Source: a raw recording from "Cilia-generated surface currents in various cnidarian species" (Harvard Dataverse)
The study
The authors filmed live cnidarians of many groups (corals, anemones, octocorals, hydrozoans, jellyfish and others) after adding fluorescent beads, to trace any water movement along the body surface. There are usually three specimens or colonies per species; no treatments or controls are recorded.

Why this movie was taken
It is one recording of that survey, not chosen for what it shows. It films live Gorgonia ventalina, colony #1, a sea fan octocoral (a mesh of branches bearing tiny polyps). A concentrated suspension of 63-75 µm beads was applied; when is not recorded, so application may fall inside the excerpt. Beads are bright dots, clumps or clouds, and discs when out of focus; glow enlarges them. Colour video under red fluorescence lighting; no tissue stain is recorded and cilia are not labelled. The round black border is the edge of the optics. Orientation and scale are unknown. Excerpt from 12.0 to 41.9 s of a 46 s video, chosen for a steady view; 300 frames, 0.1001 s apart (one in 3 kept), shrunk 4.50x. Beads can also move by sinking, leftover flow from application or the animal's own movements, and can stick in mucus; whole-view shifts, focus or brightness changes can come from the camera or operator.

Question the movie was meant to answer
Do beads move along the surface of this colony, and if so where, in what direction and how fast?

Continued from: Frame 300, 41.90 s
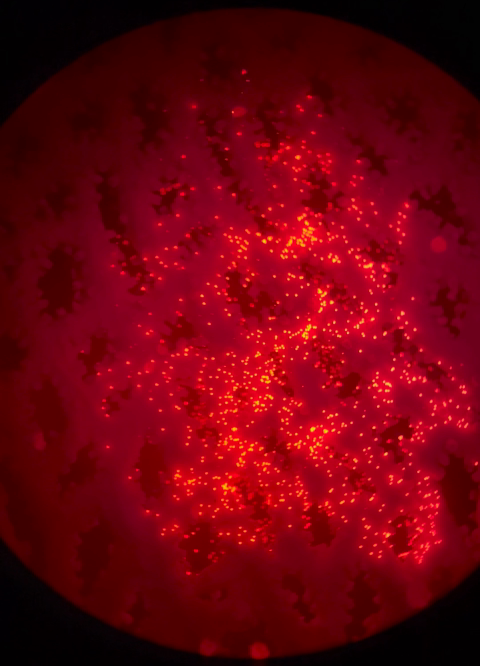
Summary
This sea fan is a mesh of living branches: polyps sit in shared coenenchyme around the openings, and in the sea outside flow carries food through the mesh. From 12.0 to about 16.5 s, pipette jets struck the tissue. Beads splayed, curled and formed rings whose centres followed the pipette, so the fan acted as a passive wall. By 16.7 s the forced flow was decaying; the densest clump still slid well over half an opening's width by 17.2 s, braking as it went. At 17.3 s mesh and beads smeared together and were back in place by about 17.6 s, indicating a jolt rather than colony movement.

From 17.5 to 25.1 s, openings lost about a third of their visible beads while branches lost about a tenth, probably because gravity or weak through-flow carried beads below branch level. The swarm's edge crept, then slowed. From 25.1 to 41.9 s, branch beads almost all kept their arrangement, while a few sharp beads crossed the mesh toward the upper margin and blurred ones travelled on differing headings, probably in slow circulation away from the tissue. No polyp contraction or tentacle extension was visible.

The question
The movie answers partly. Beads move over this colony, but I see no sustained movement that can be assigned to its surface. The fast motion at 12.0 to 16.7 s is pipette flow, and the streaks at 17.3 s are whole-view movement. The swarm's leading edge crept about half an opening's width between 17.5 and 21.3 s, then slowed, which fits residual flow. The typical branch bead does not move afterwards: about four fifths of the bead positions at 28.9 s still hold a bead at 41.9 s. The sharp beads that do move fall from about a tenth of those tracked (21 to 25 s) to 2 to 3% after 29 s. They lean toward one side, broadly away from the pipette; three suspended-looking ones slow from nearly half to about a fifth to a third of an opening's width per second. Fading numbers and mostly slowing speeds fit residual circulation better than steady cilia, but do not prove it. In colony #2, most beads likewise stayed put and the few percent that moved shared a heading. Weak ciliary flow, or flow unable to move settled or mucus-held beads, remains possible; no scale was recorded, so absolute speeds cannot be given.

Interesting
1. Branches keep beads while several openings lose them (17.5 to 25.1 s). Coenenchyme may hold particles by mucus, or simply support them from below. Retention is fairly certain; its cause is not. Tilting the fan, staining mucus and comparing neutrally buoyant beads with a dead skeleton would separate these.

2. Polyp mounds show no visible contraction to jets or bead load. Polyps may already be withdrawn, or respond too subtly for this magnification. I am confident only that no large response appears. Close-up filming of expanded polyps under graded jets, with and without beads or food, would test it.

3. A soft patch appears near the pipette-side margin at about 16.1 s and drifts across the mesh, blurring beads in turn until about 31 s; they sharpen again behind it. It covers a little over half an opening's width per second, much like blurred beads drifting in the water. Something transparent in the water is fairly certain; mucus, a small animal or poorly mixed pipette water are all possible. Side-view or schlieren imaging, with mucus staining and bead-free pipette water as a control, could identify it.

